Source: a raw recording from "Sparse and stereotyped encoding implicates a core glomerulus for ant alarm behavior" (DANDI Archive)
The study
The authors image the antennal lobe, the brain's first smell centre, in living clonal raider ants (Ooceraea biroi) given alarm pheromones, general odorants or paraffin oil (negative control), to ask how alarm pheromones are represented across glomeruli and how alike this is between individuals.

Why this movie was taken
It is one of many recordings, from the unilateral alarm pheromone set, and was not chosen for what it shows. A worker 92-99 days into adulthood (ObirOrco-QF2, 15xQUAS-GCaMP6s, ie1-DsRed) received 48% 6-methyl-5-hepten-2-one from 2.3 to 7.3 s. GCaMP6s in olfactory sensory neuron axons brightens as calcium rises. Two-photon imaging of the right lobe; up is lateral, right is anterior, though the picture may be rotated or mirrored. Left panel: fluorescence, dim planes brightened. Right panel: rise over the first two volumes, black (0% or less) to white (+150%); falls are not shown. Forty volumes, about 1.2 s apart, 0-47.18 s; 0.385 µm per pixel. Maximum projection of 8 of 33 planes (35-140 µm deep, 15 µm apart), so depth is lost and structures between planes may be missed. Sideways shifts were cancelled per plane; depth drift and bleaching were not corrected. Movement or drift can cause speckle, patches or bright edges at right.

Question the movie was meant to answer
Does calcium in the sensory axons change around this odour stimulus and, if so, where, when and for how long?

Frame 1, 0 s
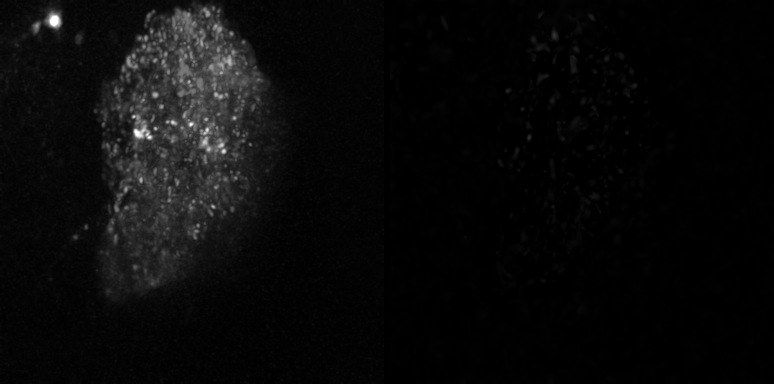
The antennal lobe is where olfactory sensory neurons from the antenna deliver their signals to the brain. Their axons terminate in glomeruli, balls of synaptic neuropil that in insects generally each collect axons carrying the same receptor; clonal raider ants have about 500. An odorant that opens receptor-Orco channels makes the neurons fire, and calcium entering their terminals drives transmitter release onto projection neurons and local interneurons, which are unlabelled here. GCaMP6s is expressed in the Orco-positive neurons, so it reports this sensory input, smoothed over a second or so by the slow indicator and the sampling. The ketone 6-methyl-5-hepten-2-one, an alarm pheromone of this species, will arrive at 2.3 s and test which glomeruli its receptors feed.

For now the axons are at rest. Resting GCaMP6s fluorescence fills the lobe, with a dense scatter of bright puncta that are probably axon varicosities or, in an ant this old, partly autofluorescent granules; their brightness alone does not show activity. Glomerular borders are hard to make out with the depths merged. The change map has only faint flecks and no glomerulus-sized rise, as expected because this volume is half of its own baseline. It therefore cannot exclude steady spontaneous firing.

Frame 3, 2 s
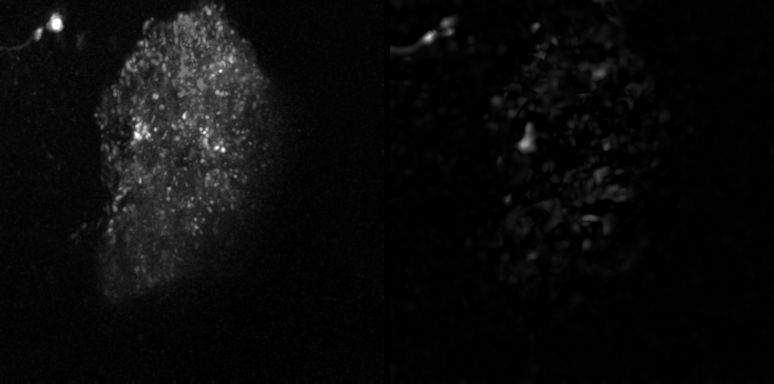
The first sign of change coincides with the odour: this volume begins at about 2.4 s, just after the ketone valve opens. A compact patch, roughly glomerulus-sized, brightens beside the lobe's brightest cluster of puncta, with fainter patches scattered elsewhere. If real, the patch would be axon terminals of one or a few receptor types loading with calcium, and a partial rise would fit GCaMP6s still climbing.

Movement is a serious rival. A bright, cell-like body outside the lobe, with a thin process, shows a rise of similar strength along that process. Meanwhile, puncta inside the lobe change their pattern and small spots beside it fade. Sensory terminals responding to odour would not explain all that, whereas the brain shifting in depth would, perhaps because the ant moved. The previous volume was quiet, but it forms half of the baseline. I would call this a candidate onset: calcium should persist and fill a stable glomerular outline in the next volumes.

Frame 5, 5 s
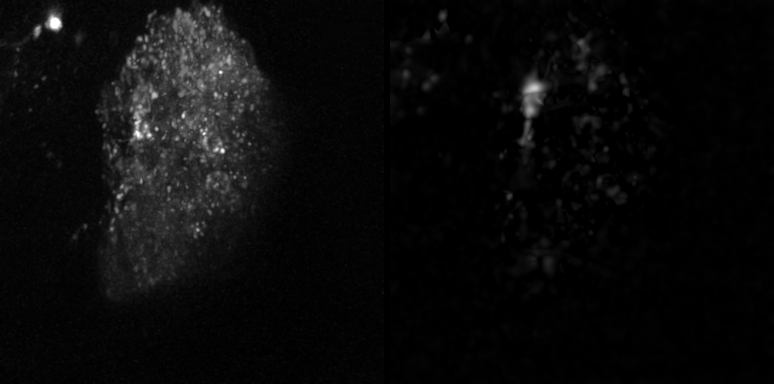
About 2.5 s into the ketone pulse, the sensory axons are probably loading calcium in one small region of the lobe. The rise appears faintly a little above the candidate patch in the intermediate volume, then strengthens and fills a compact area of about one or two glomeruli, where GCaMP6s also brightens in the fluorescence. Growth in place over two volumes fits receptor-driven firing accumulating calcium in terminals of one or a few receptor types while the slow indicator climbs. Most of the lobe shows only patches that flicker, including one across the lobe that brightens and fades, so any ketone input visible here is sparse.

The earlier candidate persisted for one volume but has shrunk to a narrow strip, so it was probably not the main response. The outside process lost its rise quickly, which fits movement. New spots beyond the lobe suggest that depth is still shifting, so a glomerulus moving into a sampled plane remains possible.

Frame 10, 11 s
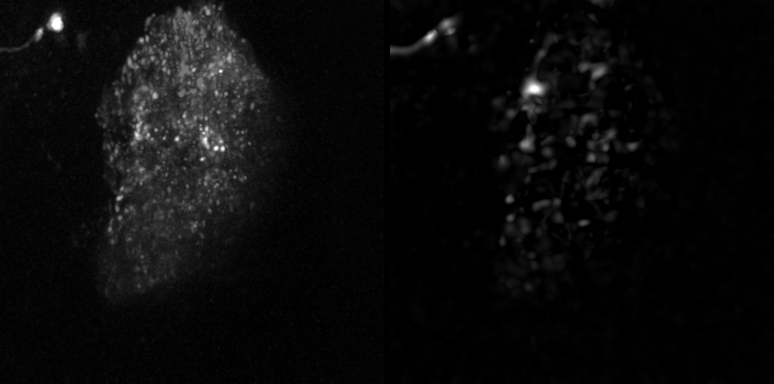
The sensory axons in the same small region keep much of their calcium rise after the ketone valve closes at 7.3 s, but they are already past their peak. GCaMP6s fluorescence over the core is highest at 6 s, roughly double its starting level, and has lost about two fifths of that rise by 11 s. The change map hides this slow fall, because its core sits at the ceiling at 6, 7, 10 and 11 s and softens only at 8 s. The weaker neuropil just below fades faster. Such a gradual decline is slower than GCaMP6s unbinding alone should give, so lingering ketone, slow receptor shut-off or continued firing probably sustains some calcium.

Depth drift still competes. The outside process regains its rise from 6 s and is strong at 11 s, while speckle spreads through the lobe and puncta exchange brightness. The candidate patch from 2 s, about 20 µm below the core, also returns, strongest at 7 s and weaker at 10 and 11 s, and its swings probably reflect movement. The dip at 8 s coincides with less speckle. A fixed location favours a local sensory response. At 11 s a second cluster of puncta, about 30 µm farther inside the lobe, brightens slightly, too newly to interpret.

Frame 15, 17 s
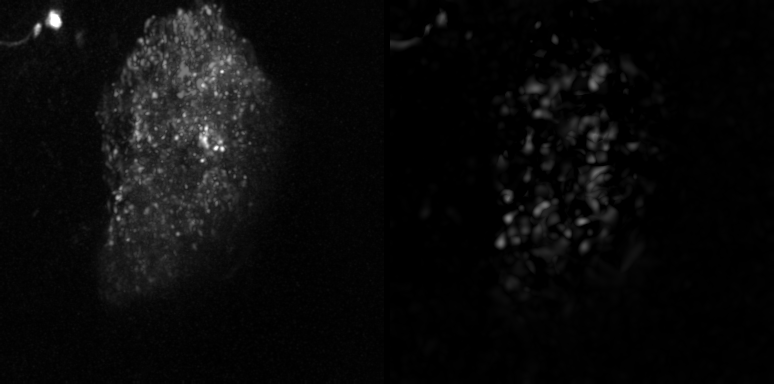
The calcium rise in the responding axons is subsiding, probably as firing driven by the ketone ends and terminals pump calcium out. The core holds in the change map at 12 s, drops abruptly at 13 s, partly rebounds at 15 s and is only a weak patch by 17 s, nearly 10 s after the valve closed. The fluorescence falls more smoothly, from about 60% above its start at 12 s to under 20% at 17 s, so the dip and rebound are more likely depth shifts than bursts of firing.

A second group of terminals, about 30 µm farther inside the lobe, now probably holds more calcium. The puncta there that began to brighten at 11 s are up by more than a quarter at 13 s, and stay bright while most of the lobe dims. In another trial of this ant with the same ketone, axons at nearly the same place brightened only after the pulse, so this may be a slower input, although the rise here is small.

Drift still confuses both readings. The outside process loses most of its rise by 17 s, and the initially brightest puncta, below the core, fade steadily without a calcium-like time course. The spreading speckle is fragmented rather than glomerular and is probably drift, not late recruitment of many receptor types.

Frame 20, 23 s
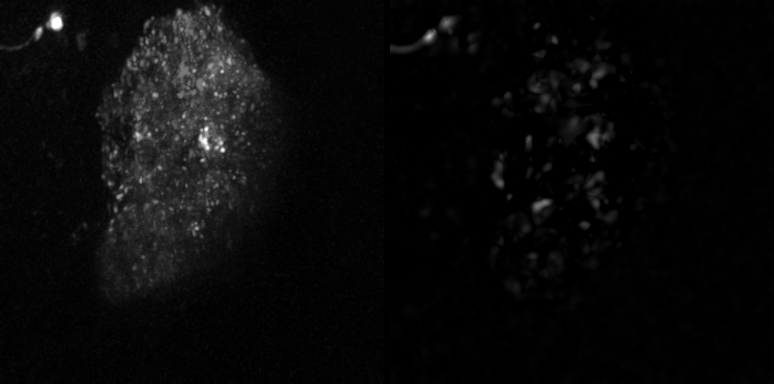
The responding axons near the lobe's edge appear to be settling near baseline after the ketone, but the core flares once more on the way. Its rise returns at 18 s to about its 15 s level, weakens at 19 s, falls again at 21 s and is faint by 23 s. The fluorescence over it barely follows and speckle peaks in the same volume, so a shift of depth explains the flare better than a second wave of firing. A softer patch about 20 µm farther inside the lobe also strengthens at 18 s and fades by 22 s; it is a different structure, and its fluorescence stays below its start.

The second cluster of puncta, now the lobe's brightest, stays above its starting fluorescence through all these volumes while the rest of the lobe is dimmer. Calcium lasting in one group of terminals could do this, and its steadiness separates it from the flicker, but a lasting change in depth could too.

Drift better explains most of what else changes. The outside process regains its rise from 21 s, while a strip along the lobe's edge lights up. A compact spot lower in the lobe simply persists. Speckle thins by 23 s, which supports treating its earlier spread as movement rather than broad receptor recruitment.

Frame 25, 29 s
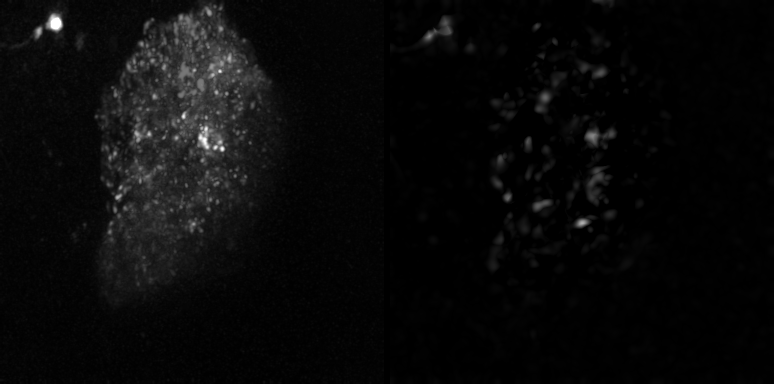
The responding axons near the lobe's edge show no renewed input during these six seconds, and what remained of their ketone response is gone by the end. The core is faint at 24 s, returns weakly at 25 s and is lost by 29 s, when its fluorescence is slightly below where it started. The separate soft patch farther inside the lobe also comes and goes, at 25 and 27 s, as expected from tissue slipping in and out of a sampled plane rather than from terminals refilling with calcium.

Other structures support movement. A thin strand appears just outside the lobe's lower border at 27 s and fades by 29 s, while the rise along the outside process drops abruptly at 24 s and only partly returns. Speckle spreads through the lobe from 25 to 28 s, then thins. A few small spots persist, including a new one lower in the lobe from 27 s.

The second cluster, which began to brighten at about 11 s, keeps its rise, roughly a fifth or more above its starting fluorescence as the lobe as a whole dims. Calcium lasting in those terminals is possible, because the rise began soon after the pulse and does not follow the speckle, but a displaced resting position remains an alternative.

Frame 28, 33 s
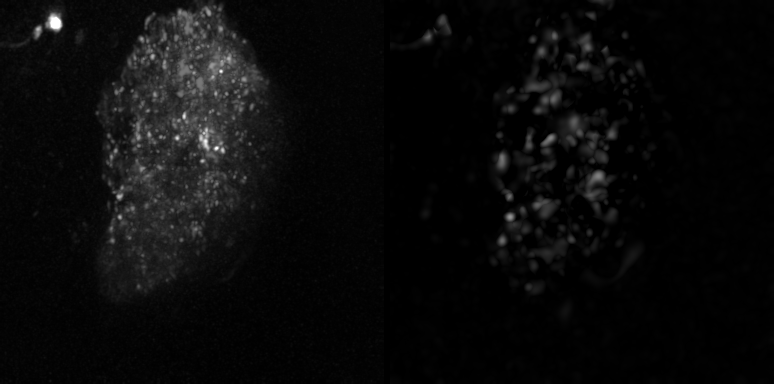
The sensory axons probably receive no new odour-driven input here; the lobe seems to be shifting in depth again, over 20 s after the ketone valve closed. Speckle spreads through much of the lobe from 30 s and stays fragmented, without the steady glomerular outlines expected if more receptor types were firing. The strand outside the lower border returns at 30 s, weakens at 31 s and is clear again at 33 s, and the outside process flares at 30 s before losing much of its rise.

The core near the lobe's edge regains only a weak, smeared rise in the change map, and its fluorescence stays slightly below its starting level, so its response has not resumed. The soft patch farther inside the lobe returns at 31 s and strengthens slightly by 33 s. Spontaneous firing could do this, but its reappearance amid the speckle makes a structure moving back into a sampled plane more likely. The rise over the second cluster of puncta weakens at 31 to 33 s, so either its calcium is falling or it is sliding out of the plane, and the lower spot has faded. A crescent below that cluster persists, without following the odour's timing.

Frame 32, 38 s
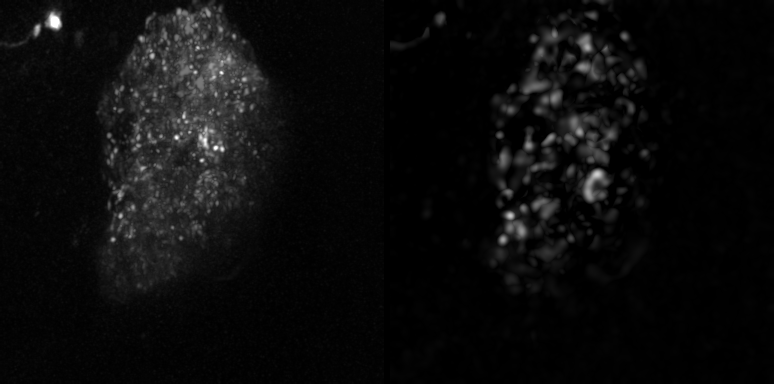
The sensory axons show a steadier rise in one place, but about 30 s after the ketone valve closed it is probably a glomerulus moving into a sampled plane. The crescent below the brightest puncta thickens at 34 s, curls into an open ring by 36 s and holds at 38 s, while a rounded cluster of puncta becomes clearer there in the fluorescence. A similar cluster already showed at this place from about 2 s, just as the lobe first moved, and then faded. In honey bees, sensory axons end mainly in the outer layer of most glomeruli (PMC3807565), so a ring could be that rim entering the plane. Spontaneous firing of one receptor type, or a slow response, could also fill the rim with calcium, and its steadiness keeps that possible.

Drift has support elsewhere: speckle thickens toward the lobe's upper part by 38 s, and the strand outside the lower border fades from 34 s, then faintly returns. The core near the lobe's edge shows only a weak rise in the change map and no clear gain in fluorescence, so the ketone-responsive region has no renewed response. The soft patch farther inside weakens at 36 s and recovers by 38 s.

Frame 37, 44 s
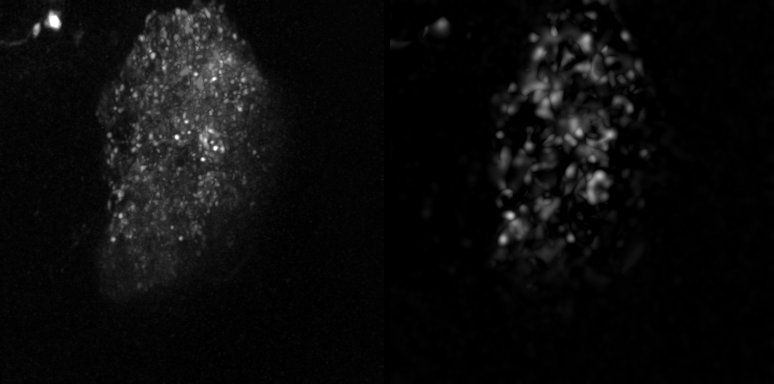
The sensory axons show no clear new input more than 35 s after the ketone valve closed; the lobe seems to have settled at a depth different from its baseline. The same fragmented speckle persists in nearly the same places from 40 to 44 s, a stability that fits a lasting displacement better than shifting activity among receptor types.

The volume at 39 s helps with the ring below the brightest puncta. The ring weakens and breaks up just as the strand outside the lower border brightens, then returns at 40 s as the strand fades. One brief movement probably did both, which strengthens the view that a glomerular rim is sitting in a sampled plane, although steady calcium in those terminals is not excluded.

The core near the lobe's edge regains a moderate rise in the change map at 42 and 44 s, when speckle is heaviest. The fluorescence gains only a little at its centre, and the region as a whole stays near its starting level, so this is probably tissue moving through the plane rather than renewed firing. The soft patch farther inside the lobe strengthens slightly at 41 and 42 s, while a curved edge higher in the lobe brightens and dims again by 44 s.

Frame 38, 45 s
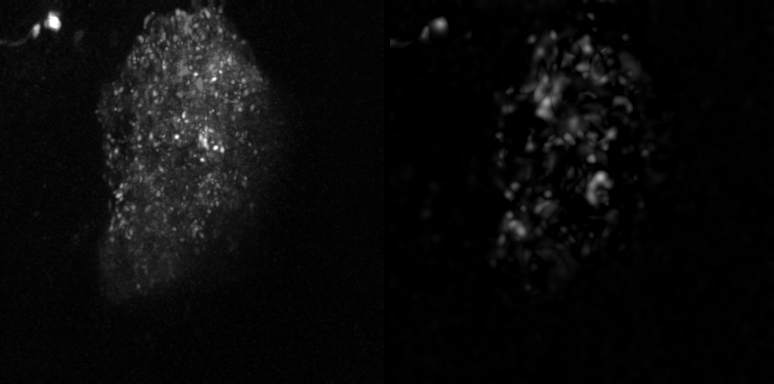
The sensory axons still show no renewed odour-driven input, nearly 40 s after the ketone valve closed; what changes within this single volume is probably the depth of the lobe. Small rises fade together across the lobe, and some puncta near its lower edge dim or vanish in the fluorescence as well, which terminals merely clearing calcium would be unlikely to do all at once. My view that the lobe had settled was therefore premature.

The larger rises survive: the ring below the brightest puncta loses part of its lower side but keeps its strong arc, and a patch in the upper lobe remains. A shift of a few micrometres could remove single varicosities from a plane yet leave a glomerulus partly inside it, so this still fits displacement, though steady calcium in those terminals also would. The weak rise at the core near the lobe's edge falls with the speckle, as does the soft patch farther inside, giving no sign of a second response.

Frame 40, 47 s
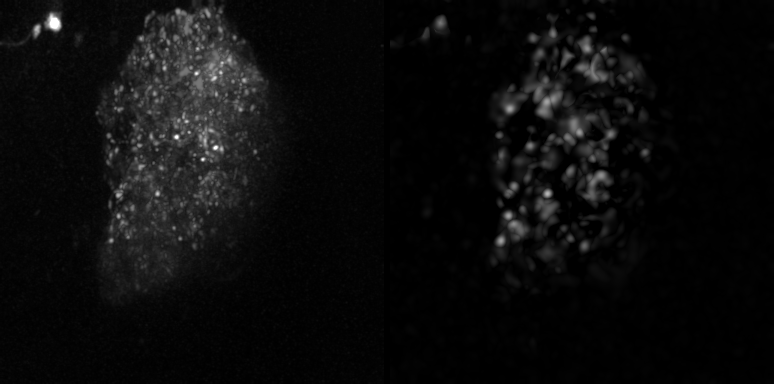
The sensory axons end the recording without a clear second wave of odour input; the lobe is probably still moving in depth, about 40 s after the ketone valve closed. Small rises that had faded together at 45 s return through 46 and 47 s along one side and the lower lobe, while the brightest cluster loses some of its puncta in the fluorescence. Widespread calcium entry would not remove puncta, but a shift in plane would. A crescent in the upper lobe flares at 46 s and dims by 47 s, and the ring below the brightest puncta softens, both too briefly to suggest new input.

The core near the lobe's edge and the soft patch farther inside change only within their earlier flicker. Across the movie, the best candidate for ketone-evoked input remains that core, rising during the pulse and largely subsiding by 17 s apart from a flare at 18 s that was probably movement. The cluster farther in, brighter from about 11 s and back near or below its starting level only now, is a weaker candidate for a slower input. This drifting trial alone cannot prove either or fix their durations, and responses between planes could be missed.

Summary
Orco-positive sensory neurons in the antenna turn odour binding into firing. Calcium then enters their terminals in antennal-lobe glomeruli and drives transmitter release, and GCaMP6s reports that calcium slowly.

The axons were near rest at 0 s. A patch at 2 s was probably movement. By 5 s, during the ketone pulse, terminals in one compact region near the lobe's edge brightened, about 9 by 15 µm and probably one or two glomeruli. Fluorescence in this core peaked at 6 s, kept over half its rise at 11 s, after the valve closed at 7.3 s, and was close to its start by 17 s. A flare of the core at 18 s was probably a depth shift.

From about 11 s a second cluster of puncta, some 30 µm farther inside the lobe, brightened modestly and mostly stayed so until about 44 s, weakening at times, while the rest of the lobe dimmed. Meanwhile the lobe drifted in depth: puncta were exchanged, the initially brightest cluster faded, speckle spread and a ring formed at 36–38 s. A process outside the lobe came and went with no link to the odour.

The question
Probably yes. Calcium in the sensory axons rose in one small region near the lobe's edge, starting between about 3 and 5 s, peaking at about 6 s and largely subsiding by 17 s. The 0, 5, 11 and 17 s frames show this best, and by 29 s the core is gone. Its fixed place, growth during the pulse and visible brightening in the fluorescence favour odour-evoked input. In another trial of the same ant, the same ketone brightened nearly the same place by 5 s with little speckle, so drift is unlikely to be the cause. Drift does keep the duration uncertain. The second cluster is a possible slower response, at lower confidence. Speckle at 38–47 s is not convincing activity. No paraffin oil trial was compared, and responses between planes could be missed.

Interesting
1. The core outlasted the valve's closing by several seconds, and in the other trial of this ant it faded only by about 35 s. Lingering ketone, slow receptor shut-off or continued firing could prolong input to the terminals, and drift may have shortened the response here. Confidence is moderate. Repeated pulses with measured odour concentration, finer depth sampling and antennal recordings would separate these.

2. The second cluster brightened only after the pulse. In the other trial, axons at nearly the same place also rose late, from about 10 s, and stayed bright for over 20 s. A receptor type with slow onset or offset could do this; confidence is low to moderate, because the rise here is about a quarter and the lobe was moving. Paraffin oil and repeated ketone trials with continuous depth imaging would test it.

3. The ring at 36–38 s surrounds a rounded cluster of puncta that also showed at 2–6 s, and persists, softened, at 47 s. It may be a glomerular rim rich in sensory terminals; I am moderately confident it is structural, less so that calcium is unchanged. A dense stack with synaptic staining would show the anatomy, and a calcium-insensitive label in the same axons would separate drift from calcium.

